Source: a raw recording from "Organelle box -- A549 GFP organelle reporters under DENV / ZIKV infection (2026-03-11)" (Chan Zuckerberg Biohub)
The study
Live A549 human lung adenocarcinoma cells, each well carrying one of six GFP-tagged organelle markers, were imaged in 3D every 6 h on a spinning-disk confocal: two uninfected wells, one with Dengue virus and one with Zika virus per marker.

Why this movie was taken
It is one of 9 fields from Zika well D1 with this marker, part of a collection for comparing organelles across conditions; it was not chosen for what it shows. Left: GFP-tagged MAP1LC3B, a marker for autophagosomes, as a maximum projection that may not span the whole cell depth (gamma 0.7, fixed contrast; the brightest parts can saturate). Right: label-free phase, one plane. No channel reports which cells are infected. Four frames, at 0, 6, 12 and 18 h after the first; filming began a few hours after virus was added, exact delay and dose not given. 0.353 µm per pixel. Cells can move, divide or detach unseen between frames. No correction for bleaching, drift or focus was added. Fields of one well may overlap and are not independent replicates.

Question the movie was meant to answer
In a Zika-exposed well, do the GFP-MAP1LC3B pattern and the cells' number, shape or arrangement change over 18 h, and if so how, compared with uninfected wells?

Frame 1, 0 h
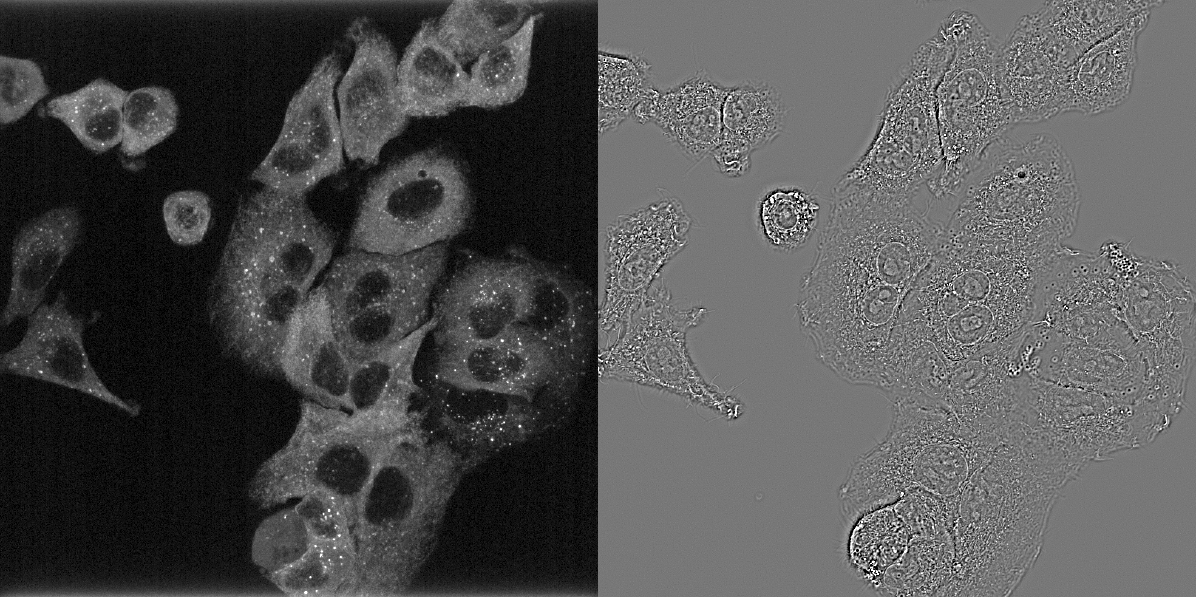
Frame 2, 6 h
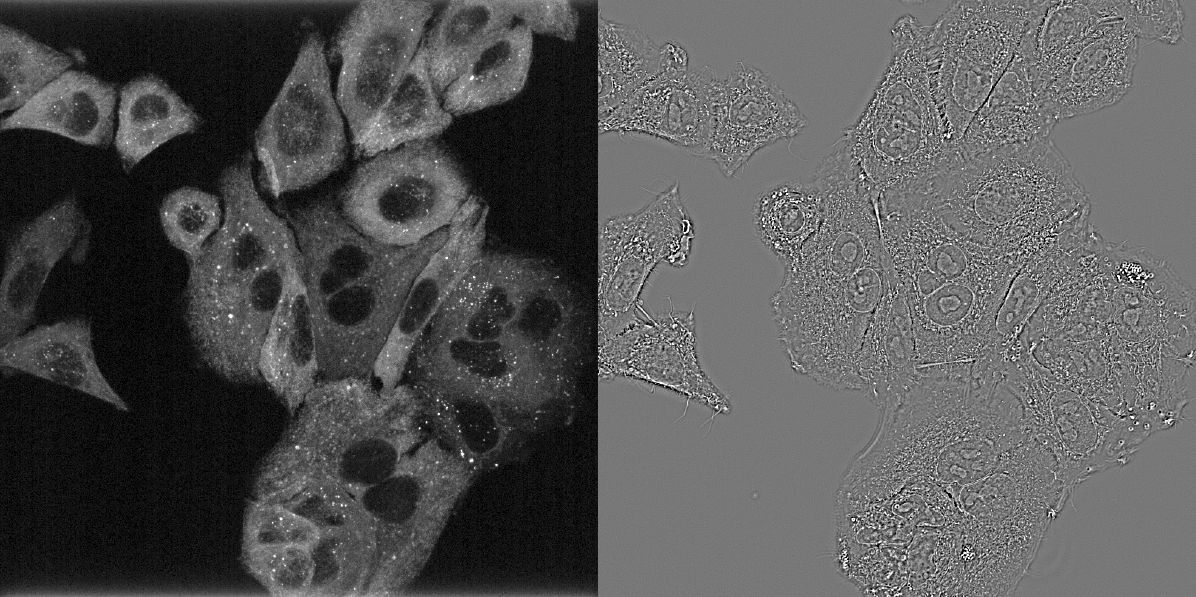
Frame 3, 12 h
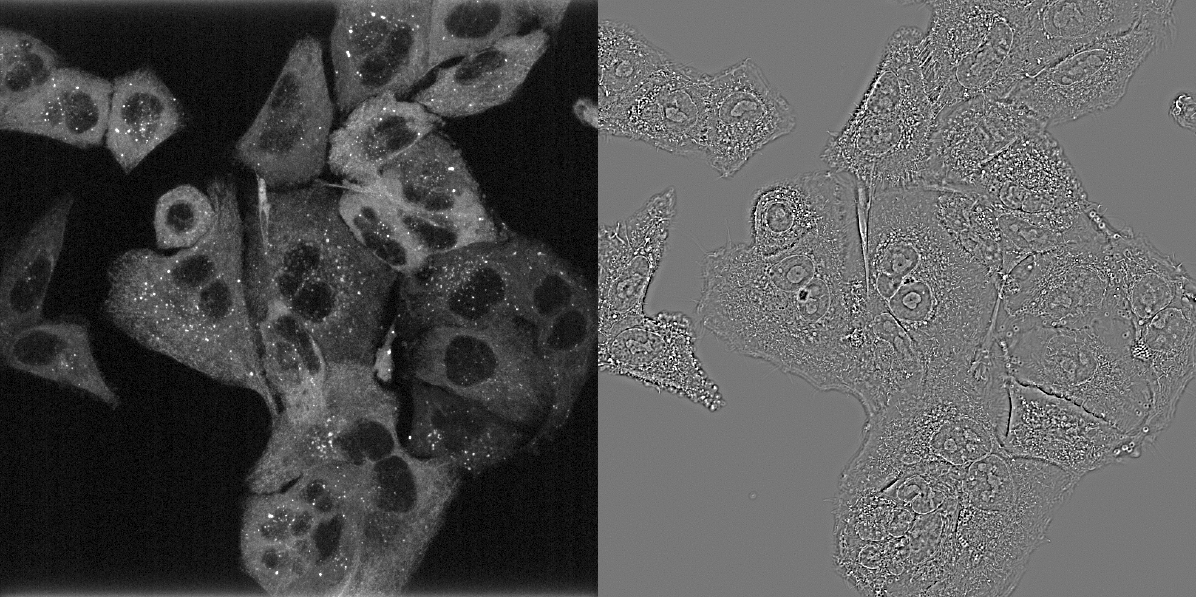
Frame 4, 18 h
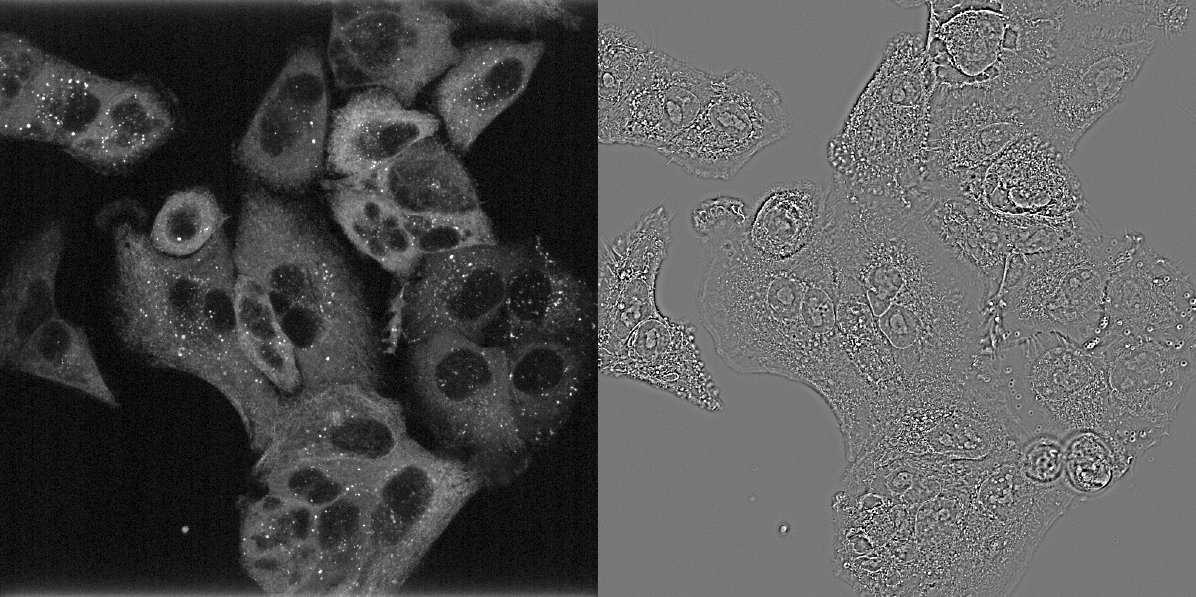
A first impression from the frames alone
Probable division leaves progeny with several LC3-free compartments, and more are visible later. Seen: a rounded cell with even LC3 and no nuclear void at 0 h is replaced at 6 h by small LC3-bright cells with more than one void. By 12-18 h the same area holds a cluster of unequal voids, several outlined like nuclei in phase. Known: multipolar or lagging-chromosome mitosis gives lobed nuclei and micronuclei, which occur in cancer lines, and Zika can vacuolate some other cells. Inference: an abnormal mitosis is the simplest reading. The apparent later increase could be further nuclear splitting, vacuoles, or more small cells packed there. Similar compartments occur in uninfected fields, so Zika is not implied.

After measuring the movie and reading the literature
Lobed or split nuclei after one cell division
In a Zika-exposed dish, a lung cancer cell that had rounded up, probably to divide, was replaced within six hours by two cells with lobed or split nucleus-like spaces, but an uninfected dish shows the same thing more clearly, so the virus is not needed to explain it.

What cannot be tested comes first: no DNA or envelope channel and a 6 h gap mean that neither the identity of the compartments nor the kind of mitosis can be shown here.

A dividing cell rounds up and takes its nucleus apart, so a cytoplasmic reporter such as GFP-LC3 fills the space the nucleus normally excludes. A cell at the lower end of the island looks like that at 0 h: rounded in phase, evenly grey in GFP, no bounded void and few puncta. Fewer LC3 puncta in mitosis are established. Six hours later two GFP-bright cells lie there, with lobed or double voids. By 12-18 h about five to seven unequal voids occupy the spot, several with rounded phase outlines.

Two corrections are needed. Small multi-void neighbours already touched the rounded cell at 0 h, so two of the later nuclei are probably theirs. The apparent increase is weak: later voids are shallow, cells spread, and the field edge cuts the group.

An eye survey of six movies found six rounded void-free or dividing events. Clear multi-void progeny followed in two of six: this one and one in an uninfected well, where two cells with about 3-4 and 2 voids carry nucleolus-like bodies in several. One Zika event gave lobed nuclei, two uninfected events ordinary nuclei as far as visible, and one could not be traced. The survey was unblinded and too small for a rate.

Some results go against a simple mis-segregation story. In ZIKV_4 a pair in cytokinesis with one plate-like band each became cells with lobed or C-shaped nuclei, so a two-way division may suffice. ZIKV_4 also contains flat cells with little or no void, so a missing void alone does not mean mitosis. Phase texture was neutral, small-void density too crude, and an automated search for rounded cells failed its control.

The maximum projection matters: cytoplasm and puncta above a folded nucleus can break one void into several. It cannot explain the whole event, since rounding and several outlines are also in single-plane phase.

I put 85% on a division leaving lobed or multi-part nuclei, and 55% on mis-segregation as the reason. Zika as the cause is about 5%. No paper accompanies the data. The nearest opened work, PMC2851613, already films micronuclei and multinucleated cells emerging from faulty mitoses; Zika raises such errors in other cells. What remains is one more unlabelled example in A549. It is ordinary.

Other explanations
1. Division without mis-segregation, daughters having lobed or infolded nuclei that the projection breaks into separate voids: about 30%. For: crescent-joined voids at 6 h and the ZIKV_4 pair. Against: separate rounded phase outlines at 12 h.
2. Several small cells packed together, each with its own nucleus: explains part of the cluster (the pre-existing neighbours); as the whole explanation about 8%.
3. Cytoplasmic vacuoles, virus-induced or not: about 5%. For: no DNA label. Against: multi-void cells in uninfected wells, with nucleolus-like bodies in the best case; the texture test is neutral.
4. Projection or other artefact for the whole event: about 2%; the rounded cell and several outlines also appear in single-plane phase.
The headings above and the 55% mis-segregation case are alternatives. Two add-ons are not exclusive of them: Zika as the cause (about 5%; reported in other cells, checks, but matched here in an uninfected well), and nuclear splitting after 6 h (about 10%; spreading explains the extra shallow voids more simply).

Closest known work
Nearest opened: PMC2851613 (passages), HeLa H2B-GFP time-lapse: micronuclei arise after mitosis from lagging chromatids or bridges, multipolar mitoses often give multinucleated cells, buds can arise in interphase. Same: one division, multi-compartment progeny. Differs: HeLa, DNA label, hydroxyurea stress. Left as new: nothing beyond one more unlabelled example in A549.
PMC5180086 (passages opened): Zika-infected human neural progenitors have more aberrant mitoses than mock, and more LC3. Same virus; differs in cell type, H2B label, 10 min frames and at least 500 mitoses per condition.
PMC5303270 (passages opened): Zika gives extra centriolar foci and multipolar spindles in HeLa and CHME-5 cells; similar with dengue in HeLa. Differs: not A549.
PMC3071733 (passages opened): HK2 lung carcinoma line, 2.37% of control divisions multipolar. Same: spontaneous errors in a lung cancer line. Differs: not A549.
PMC2289843 (passages opened): multipolar cancer-cell mitoses with uneven segregation.
PMC5129964 (passages opened): fewer LC3 puncta in mitosis. PMC7138195: search opening only, macroautophagy repressed in mitosis.
No A549 baseline was found in two searches.

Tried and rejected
Automated search for rounded void-free cells: failed its control, missing both the main-movie cell and the central uninfected2_3 cell, so it was discarded and replaced by an eye survey.
Automated small-void density: Zika 1.9-8.9 and uninfected 1.6-8.6 per 10,000 µm²; it overlaps, and swings within a field (uninfected2_3: 8.1 at 6 h, 1.6 at 12 h). It merges lobes, counts gaps, and found only three small voids in the uninfected positive case where five or six voids in all are visible. It shows no obvious excess and cannot give rates or exclude a modest difference.
Phase texture: neutral, and not validated on a known vacuole.
Not done: blinded per-cell counts, DENV movies, DNA or envelope test (no such channel).

